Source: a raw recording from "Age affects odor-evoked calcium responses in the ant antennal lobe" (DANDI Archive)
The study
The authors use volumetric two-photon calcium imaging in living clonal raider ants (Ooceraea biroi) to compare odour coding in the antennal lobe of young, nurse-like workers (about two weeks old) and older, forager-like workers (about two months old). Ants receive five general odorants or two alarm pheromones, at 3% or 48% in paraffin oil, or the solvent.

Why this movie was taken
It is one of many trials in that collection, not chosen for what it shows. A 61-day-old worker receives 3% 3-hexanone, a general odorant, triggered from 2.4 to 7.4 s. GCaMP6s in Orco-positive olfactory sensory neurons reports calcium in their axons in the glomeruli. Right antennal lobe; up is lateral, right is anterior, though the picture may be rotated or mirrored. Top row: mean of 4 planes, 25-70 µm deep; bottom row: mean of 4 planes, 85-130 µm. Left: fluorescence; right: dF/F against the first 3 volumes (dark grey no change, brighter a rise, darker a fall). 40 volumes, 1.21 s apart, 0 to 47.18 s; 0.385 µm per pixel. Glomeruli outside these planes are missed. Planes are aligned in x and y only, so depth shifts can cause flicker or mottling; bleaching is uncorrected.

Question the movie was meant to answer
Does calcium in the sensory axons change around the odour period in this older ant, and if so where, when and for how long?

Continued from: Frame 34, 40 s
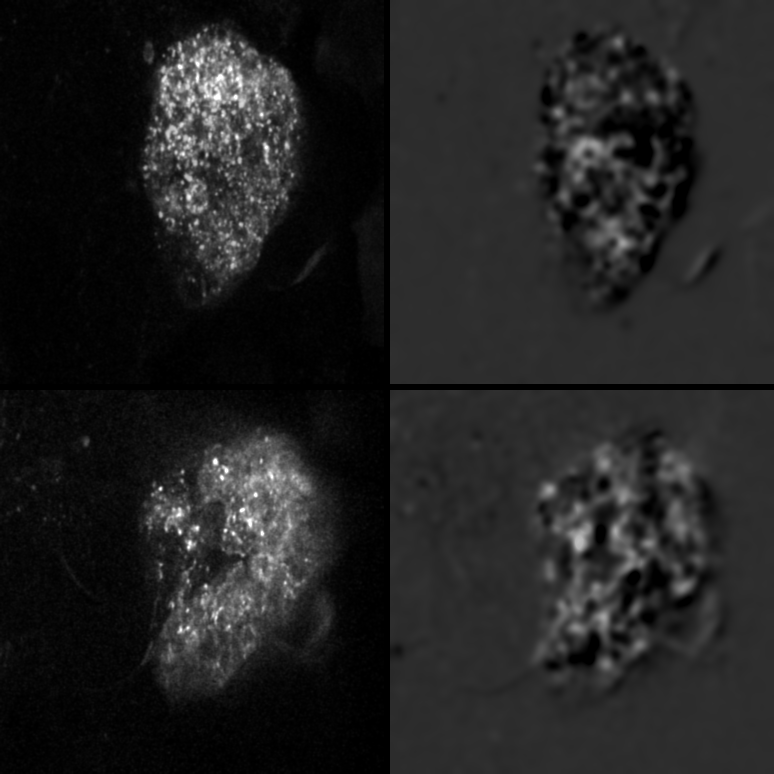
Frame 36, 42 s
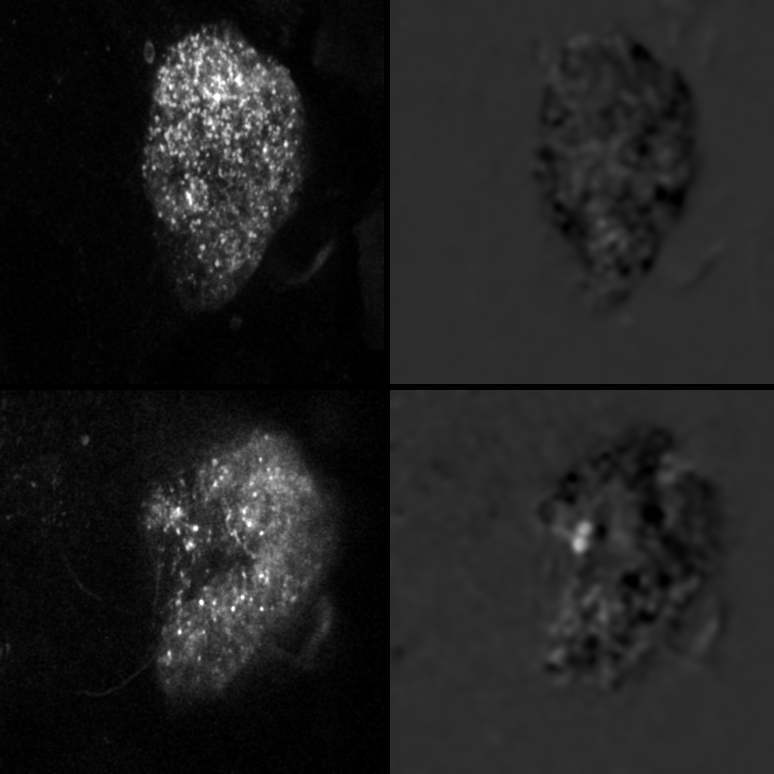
The lobe slides back toward its starting depth, which unmasks the posterior terminals still bright about 35 s after the odour trigger ended. The deep mottle eases at 41.1 s, and by 42.3 s both deep and shallow terminals are much closer to baseline. So quick and broad a reversal confirms that most of the preceding pattern was displacement, not recruitment followed by inhibition. The mild darkness that remains, about 5% below baseline across the lobe, could be residual offset or bleaching.

The two posterior spots stand out again because the tissue around them settles, not because they brighten: their rise is about 73% above baseline, lower than at 39.9 s. They are conspicuous when most of the lobe is near its reference depth, so persistent but slowly falling calcium is the better reading, although a small local shift of varicosities remains possible.

At the lateral edge only a faint rise of about 5-10% remains, so the odour-period response has largely faded to near baseline over the 35 s since the trigger ended. Shallow terminals show no convincing response.

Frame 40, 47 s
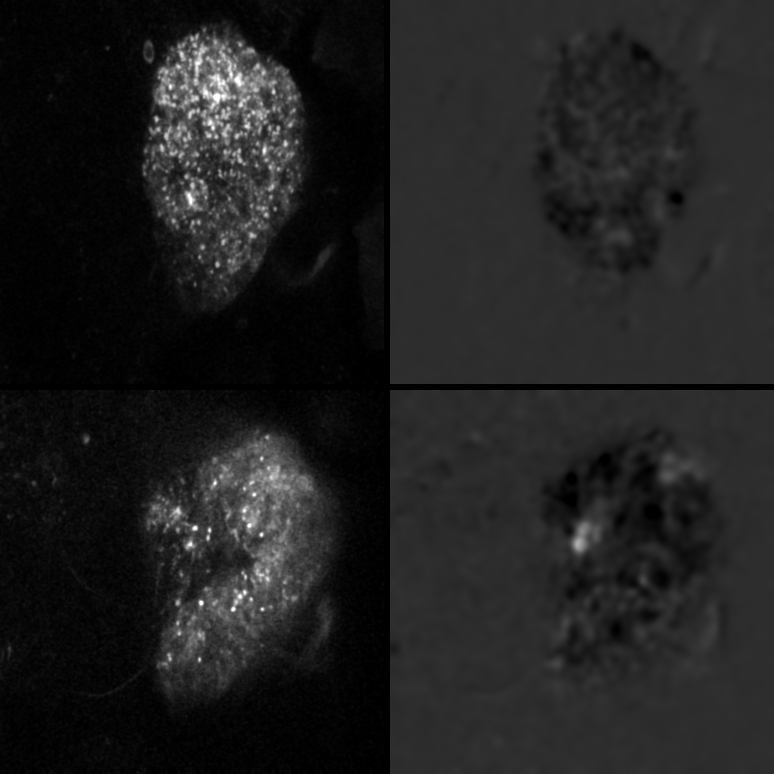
The lobe is still shifting in depth as the recording ends, and no sensory axons are convincingly newly recruited. Shallow terminals mottle at 43.6 s, settle, mottle strongly at 46 s and settle again. Such reversals between successive volumes affect intermixed spots together and fit recurring muscle or haemolymph movement better than calcium.

The posterior terminals remain raised, at about 60-70% above baseline and about a third of their peak. At 46 s one of their two spots blurs, and the neighbouring pair of puncta returns to focus, replacing the dark spot with a diffuse rise; by 47.2 s the blurred spot is back. This movement changes the patch's outline, but the long decline of its signal fits calcium slowly clearing from terminals that switched on late.

The lateral patch is only about 5-13% above baseline 40 s after the trigger ended, against a peak near 110%. Its slight strengthening from 44.7 s is too small to separate from focus, so the response has nearly ended. Its onset during the odour makes this glomerulus the best candidate for a 3-hexanone response, and movement blurs only the last part of its tail.

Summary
The antennal lobe receives smell input through Orco-positive sensory axons, whose calcium GCaMP6s reports here. In insects generally, axons sharing a receptor converge on one glomerulus, so an odour should load calcium into a few compact patches. At rest (0 to 1 s) the terminals showed only mottling. One deep glomerulus at the lateral edge then rose about 2.4 s after the trigger, near 4.8 s, roughly doubled its fluorescence by 7 s and held to about 12 s. It then declined slowly, to about half its peak by 25 s and nearly to baseline by 42 s. Two weaker deep anterior foci emerged during the odour and faded by about 30 s, the more medial one varying strongly with movement. A small shallow group near the medial tip also rose by 7 s, but depth movement soon obscured it. A separate group of posterior terminals rose at 15.7 s, over 8 s after the odour, peaked near 22 s at almost three times its resting fluorescence and fell to about a third of that rise by the end. The lobe also shifted repeatedly in depth, most strongly near 19, 30, 40 and 46 s, producing reversible mottle that is neither recruitment nor inhibition.

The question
Yes, for one place in these planes. Calcium very probably rose in one lateral deep glomerulus during the odour. Its terminals were quiet at 0 and 1 s, about 60% above baseline in the 5 s frame and about 110% at 8 s, with a stable outline. The rise stayed near its peak for about 5 s after the trigger ended and fell by half over roughly another 12 s; only its weak end is lost in movement. The same place rose in another 3-hexanone trial of this ant and not during ethylpyrazine, which argues against movement or a general reaction to the stimulus. The anterior foci rose in that repeat too, within a more diffuse brightening, so they are probable to possible further responders; the shallow medial group is only possible, since it also rose weakly with ethylpyrazine. The posterior signal began too late to be assigned to the odour and also occurred with ethylpyrazine. No solvent trial was compared, and glomeruli outside these planes were missed.

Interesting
1. The lateral axons stayed loaded long after the trigger, with a decay time near 16 s. GCaMP6 indicators lose calcium at about 1 to 5 per second (PMC5138832), so the indicator alone cannot explain this; lingering odour, continued firing or slow calcium clearance could. In fly sensory axons, odour-evoked calcium also outlasts the odour (PMC5960692). Confidence in a tail of 10 to 20 s is fairly high, in its cause low. A photoionisation detector with antennal recordings would separate these.

2. The posterior terminals switched on late while the rest of the lobe was nearly still, resolved into two bright puncta and declined slowly. In the ethylpyrazine trial the same place switched on at about 11 s, and in the 3-hexanone repeat terminals there were already bright at the start and did not rise. This suggests odour-independent activity in a few large varicosities. Confidence that it is calcium rather than displacement is moderate to high, that it is spontaneous moderate. Long recordings without odour, with a calcium-insensitive red marker, would test this.

3. Deep posterior-lateral terminals fell by 8 s, were partly restored at 36 s and were darker again at 47 s. Lobe displacement is likelier than reduced input. A similar early darkening with ethylpyrazine shows it is not particular to 3-hexanone; movement evoked by the stimulus could contribute, and confidence in that link is low. Filming antennae and mouthparts during odour and solvent trials, with depth tracking, would test it.

